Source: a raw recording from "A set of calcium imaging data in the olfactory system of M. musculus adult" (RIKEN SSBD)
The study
In vivo two-photon GCaMP imaging of the adult mouse olfactory system (sensory neuron cell bodies, their axon terminals in glomeruli, mitral/tufted cells), comparing activity during nasal airflow and during odors at several dilutions.

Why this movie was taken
It is one trial of a concentration series (butyric acid and 'Hex', hexanoic acid or hexanal) in one tracheotomized mouse; this is a blank trial, no odor, inferred from the file name. Mitral/tufted cells express GCaMP3 (brighter when calcium rises); that these are dendrites in glomeruli is inferred. Artificial sniffing, one cycle per 0.6 s (inferred). Stimulus times are not recorded; odor trials in the series are inferred to start at about 55 s. Both panels show the same 509 x 24 µm strip, 0.66 µm per pixel, enlarged 3x. Top: fluorescence, fixed contrast, lightly smoothed. Bottom: dF/F against the mean of 48-53 s, 4 µm blur, detector offset not subtracted: black no change, red +30%, yellow +80%, white +150% or more, blue -25%, cyan -50%. 207 frames, 0.106 s apart, each the mean of 3 scans, cover 48.0-69.8 s of a 73 s recording. No motion or bleaching correction, so shifts or drift can also change dF/F.

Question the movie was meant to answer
Without odor, does fluorescence in the strip change over time or with the sniff cycle, and if so where?

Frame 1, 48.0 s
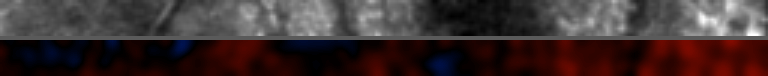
Mitral and tufted cells, the output neurons of the olfactory bulb, each send an apical dendrite into a glomerulus, where its tuft receives glutamate from sensory axons that mostly share one odorant receptor. Periglomerular and short-axon cells shape this input, and the output neurons carry the result to cortex. GCaMP3 reports calcium entering their dendrites during synaptic drive and spiking. It releases half its calcium in roughly 0.13 s at body temperature (PMC4630588), so a 0.6 s sniff can leave a clear ripple. In other work, rhythmic air movement without odor locks bulb activity to the sniff, at least partly through mechanosensation by sensory neurons (PMC7378796). Tracheotomy separates nasal airflow from breathing, and this blank trial asks what airflow and spontaneous activity do without odor.

The strip crosses several mottled, brighter patches mostly about 40-60 µm wide, probably dendritic tufts cut through glomeruli. The wide dark gap holds only sparse labelled dendrites; in butyric acid trials of this mouse part of it responds, so it is not just a vessel. The thin oblique dark line, probably a capillary, runs where two glomeruli meet. Resting fluorescence is uneven, which may reflect expression or depth as much as calcium. The tufts at the brightest end sit about 16% above their 48-53 s average, the tuft past the dark gap about 12% and the patch beside the capillary about 10%, while the bright tuft before the gap and the far side of the capillary are at theirs. This could be one phase of a sniff-linked rhythm, spontaneous activity or tissue movement; one frame cannot say.

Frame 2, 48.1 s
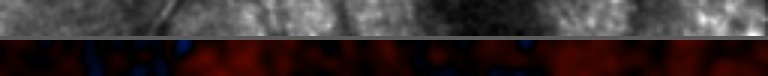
Output neurons in different glomeruli already change at different rates. Within a tenth of a second, fluorescence in the tufts at the brightest end falls from about 16% to 6% above average, while the patch beside the capillary and the tuft just past the dark gap hold at about 10-12%. A fall this size fits calcium being cleared after a brief input, since GCaMP3 can release half its calcium in roughly 0.13 s at body temperature (PMC4630588). It is also several times the noise expected when a whole tuft is averaged. The mottled dendritic pattern stays in place, so a sideways shift is unlikely; a small movement in depth remains possible, though it would have to dim one tuft and spare its neighbour.

The small dip in the dark gap has gone, as expected where sparse labelled dendrites leave a noisy baseline. A full 0.6 s cycle, about six frames, is needed to judge any rhythm.

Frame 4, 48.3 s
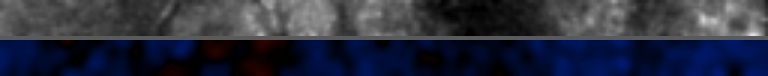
Fluorescence falls together across most of the output neurons' tufts, from a few to about 11% above average to about 7-13% below within 0.2 s. The decline is stepwise: the tufts before the dark gap and at the brightest end dip first, then the tuft just past the gap, while the patch beside the capillary only returns to its average.

The likeliest cause is the falling phase of a shared, airflow-paced drive: sensory input wanes between sniffs and calcium is cleared from the dendrites. The staggered order fits glomeruli receiving their input at different moments. The poorly labelled gap dims too, but it contains sparse dendrites and borders tufts that are dimming, so it need not mean that the tissue moved. A slight movement in depth or a blood-volume change cannot be excluded from these frames. A recovery about 0.6 s after the last high would favour a sniff link, though movement paced by the airflow could mimic it.

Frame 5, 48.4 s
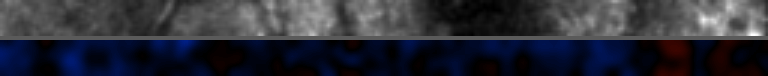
The output neurons no longer change together: tufts at the brightest end recover from about 12% below their average to it or slightly above within 0.1 s, while most others stay slightly below and the patch beside the capillary loses the last of its small elevation. Calcium entering dendrites during a burst of glutamate input could raise GCaMP3 this fast, and glomeruli with differently tuned inputs need not peak together. The step is no larger than the earlier changes here, so it looks like part of an ongoing fluctuation and not a separate response.

The split between regions does not rule out a shared, airflow-paced drive, because one sniff can reach different glomeruli at different phases. The recovery comes about 0.4 s after this end's last high, early for a peak in a 0.6 s rhythm but right for the start of a rise. The bright dendritic spots keep their positions along the strip, arguing against a lengthwise shift; movement in depth remains possible.

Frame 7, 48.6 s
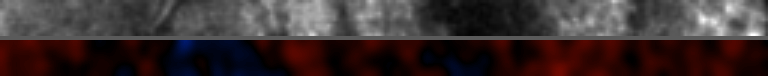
Most output neurons' tufts brighten together, from as much as 9% below average to about 6-11% above within 0.2 s. The brightest end leads, reaching about 12% one frame before the others, then eases while the remaining tufts catch up. The split at 48.4 s is therefore a short lead within a shared rise. This rise follows the last high by roughly 0.5-0.6 s, about as a sniff-paced glutamate drive would predict, with calcium entering the dendrites on each sniff. One cycle cannot establish a rhythm.

The patch beside the capillary goes the other way, sinking steadily to about 5% below average after being raised at 48.1 s. Its output neurons could be inhibited, or take up too little of this sniff's input to show it. Midway through the rise the two sides of the capillary change in opposite directions. The capillary runs between two glomeruli that respond differently in odor trials of this mouse, so opposite changes need not mean movement, and the tissue shows no matching sideways shift. Movement in depth is still not excluded.

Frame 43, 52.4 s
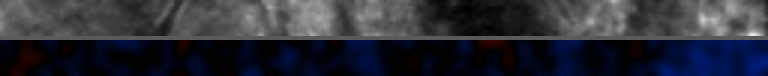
Output neurons end this interval in much the same resting state: the tufts keep their positions and mottled texture, and no glomerulus shows a lasting rise. A fluctuation with a period close to 0.6 s persists, about 13% either side of average at the brightest end and past the dark gap and about 8% in most other tufts. In the last cycle, fluorescence goes from a strip-wide low at 51.9 s through a high and back below average. The brightest end rises first and falls first, the tuft past the dark gap peaks about 0.1 s later at roughly 20%, and the far side of the capillary is still slightly raised when the brightest end has dipped.

That order repeats the rise at 48.6 s, strengthening the case for a sniff-paced rhythm, with glutamate input reaching glomeruli at different phases. The tuft past the gap loses its rise within about 0.2 s, which GCaMP3 can follow at body temperature, so this needs no tissue movement. The patch beside the capillary has a weaker and less regular rhythm: it rises clearly on some cycles, near 49.2 and 51.0 s, and barely on others. Steady inhibition there looks unlikely.

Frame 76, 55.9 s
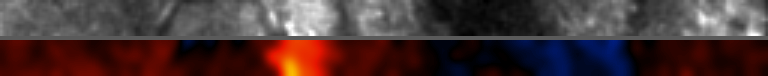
From about 55.1 s several glomeruli leave their resting rhythm together, in different directions. In the bright tuft between the capillary and the dark gap, calcium climbs over two sniffs, to about 28% at 55.3 s, back to 8%, then to about 53% at 55.8 s, and has only begun to ease. Bright processes along its border stay raised between sniffs, locally by about 80%. They brighten at the same moment as the tuft, so they are probably strongly driven dendrites. The tuft just before the gap peaks near 24%, a narrow band of dendrites just across the capillary rises by a similar amount, and the brightest end's peaks grow from about 12% to 28%.

The tuft past the gap does the opposite: it peaked near 20% at 53.4 s but now stays below average even at its peak. Selective sensory input that excites some glomeruli while periglomerular and short-axon cells restrain another would give this pattern; in other work, stronger excitation goes with stronger suppression in subsets of mitral/tufted glomeruli (PMC11908152). The onset falls at the inferred odor-start time, so a valve-related pressure step, the carrier or trace odor could be responsible; coincidence with spontaneous activity is less likely. The tissue shows no sideways shift, and the thin dip beside the capillary was already present at 48 s.

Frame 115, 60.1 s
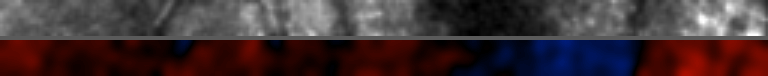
The response of the bright tuft's output neurons fades over these sniffs while two other glomeruli stay changed. Peaks in the bright tuft fall from about 42% at 56.5 s through 25-30% to about 11% at 60.0 s, and its border processes lose their rise over the same seconds, as expected when drive weakens by adaptation or inhibition and calcium is pumped out of the dendrites. The brightest end behaves differently: its output neurons swing to about 30-35% on every sniff from 56.4 to 60 s and fall back to near or slightly below baseline between. This enlarged sniff-locked response hardly adapts.

The tuft past the gap has instead dimmed further and stays about 13-28% low in the last cycle, its sniff ripple reduced. The dimming stops at the sharp border with the excited brightest end, and dendritic texture holds still, so inhibition by periglomerular or short-axon cells, or reduced input, is more likely than a focus shift. The part of the gap that dims lies next to this tuft. The roughly 0.6 s rhythm continues everywhere, with the brightest end and the patch beside the capillary peaking about 0.1 s before the bright tuft.

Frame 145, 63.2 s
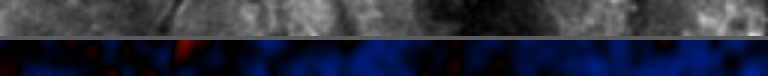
The output neurons return to near their early resting state, and the change of about 55 s ends at about 61 s. The tuft past the dark gap is still about 30% low at 60.9 s, reaches its average by 61.3 s and swings to about 12% above it by 61.8 s. A release this abrupt, confined to one glomerulus, fits the end of inhibition or the return of its sensory input; movement would have to respect the same sharp border. The brightest end's enlarged sniff response shrinks over the same seconds, from peaks of 30% at 60.0 s to about 20%. The six-second episode therefore looks like a stimulus being switched on and off, and in odor trials of this mouse this tuft is released at about the same time.

The tuft just before the gap now averages about 5% below baseline, even its peaks near zero, too small a change to call suppression. The process beside the capillary, dim by about 10-15% since about 57 s, becomes a raised streak by about 62.5 s; a dendrite on the glomerular border or a small local shift could do this.

The roughly 0.6 s rhythm survives in the same order: the brightest end and the patch beside the capillary rise first, and the far side of the capillary falls late.

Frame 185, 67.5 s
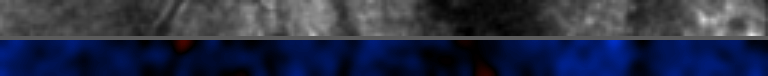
The output neurons remain near rest, with no sustained response in any glomerulus, but the roughly 0.6 s rhythm continues and its spatial order is very clear here. In the last cycle tufts at the brightest end recover first and rise about 14% above baseline, while the tuft just past the dark gap is still about 10% below its own; that tuft reaches baseline only about 0.1 s later. The sharp border between them, with dendritic texture holding still, favours calcium entry timed differently in neighbouring glomeruli, probably because their sensory inputs respond at different sniff phases. Tissue movement explains this poorly, since it would have to follow the glomerular border. The brightest end loses its rise within about 0.2-0.3 s, which GCaMP3 can follow at body temperature.

The tuft just before the gap again rises slightly above baseline at its peak, so its weak peak at 63.2 s did not last, and the tuft past the gap has reached about 19%, so its earlier dimming has fully reversed. Peaks still reach the early average in most tufts, arguing against substantial bleaching. The streak beside the capillary persists through the cycle, consistent with a lasting change at this border.

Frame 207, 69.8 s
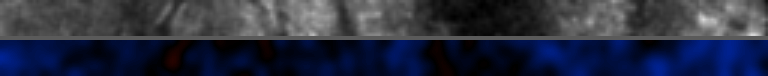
The output neurons end the movie near rest, with the roughly 0.6 s rhythm still running and no sustained response in any glomerulus. In this last cycle tufts at the brightest end recover first and peak about 6-8% above baseline. The bright tuft between the capillary and the dark gap peaks about 0.1 s later, near 11%, and holds its rise a frame longer, while the brightest end is already below baseline. Airflow-sensitive sensory axons releasing glutamate at different sniff phases would produce this staggered calcium entry. The bright tuft swung by 40-50% at 55.9 s, but its resting ripple is usually smaller than the brightest end's, so sensitivity to whatever arrived then does not simply follow sensitivity to airflow.

Across cycles at rest the brightest end takes about 0.25 s to rise and about 0.35 s to fall, the asymmetry expected of calcium entry followed by slower clearance and GCaMP3 unbinding. Blood volume or slight movement in depth could add to it but is not needed. The far side of the capillary stays mostly slightly low even at the peak, perhaps from drift, mild bleaching or weaker input.

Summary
Mitral and tufted cells receive glutamate from sensory axons in their glomerular tufts, and GCaMP3 reports the resulting dendritic calcium. Throughout the movie most tufts fluctuate every 0.60 s, by about 13% either side of average at the brightest end and past the dark gap and about 8% in most others. The brightest end and the patch beside the capillary peak first; the other tufts follow by about 0.06-0.11 s. This fits sniff-paced input reaching glomeruli at different phases.

At about 55.1 s several glomeruli change together. The bright tuft between the capillary and the dark gap reaches about 53% at 55.8 s, more in its border processes, then peaks on each sniff at declining height, near 11% by 60 s. The brightest end swings to about 30-35% on every sniff until 60 s. The tuft past the gap is instead suppressed, averaging about 17% low and reaching 30% low at 60.9 s. At about 61 s it is released within 0.4 s, the brightest end's swing shrinks, and the resting rhythm continues to 69.8 s.

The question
Mostly answered. Fluorescence changes without a nominal odor in two ways. First, a ripple at the inferred sniff period runs through most tufts. It is probably calcium: its phase jumps at glomerular borders, its order is similar before the stimulus in four odor trials of this mouse, the tissue moves sideways by less than about 0.1 µm with it, and GCaMP3 is fast enough at body temperature (PMC4630588). Movement in depth is not fully excluded. Second, between about 55.1 and 61 s one tuft is excited and adapts, one has an enlarged sniff response and one is suppressed. With no recorded sniff or valve times, neither sniff locking nor the trigger is proven, but the episode matches the inferred odor window, so the trial was probably not free of stimulus.

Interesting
1. The blank reproduces part of the odor response. In both Hex trials and with butyric acid 1:8100, the tuft past the gap is suppressed to a similar depth over the same seconds. Yet the glomerulus on the far side of the capillary, which at least doubles its fluorescence in the odor trials, shows only brief peaks of 15-20% in the blank. Simple carry-over of those odors should have driven it, so a valve pressure step, the carrier or another trace odor is more likely. I am confident of the response, not its cause. Repeat blanks with the valve disconnected, shift its timing, and monitor odor with a photoionization detector.

2. Neighbouring glomeruli peak about 0.1 s apart in a similar order in every trial examined. Their sensory inputs probably respond at different sniff phases. Confidence is moderate to high. Record airflow, add a calcium-insensitive red label, and stop or slow the airflow.

3. A process beside the capillary is about 10-15% dim from 57 s, then rises to about 20% above average soon after 61.5 s and stays raised. It lies on a glomerular border, and the same place stays raised after odor ends in other trials, so a dendrite with lasting calcium is a candidate; a small local shift or vessel change is the alternative. Confidence is low. Fill vessels with fluorescent dextran and repeat.

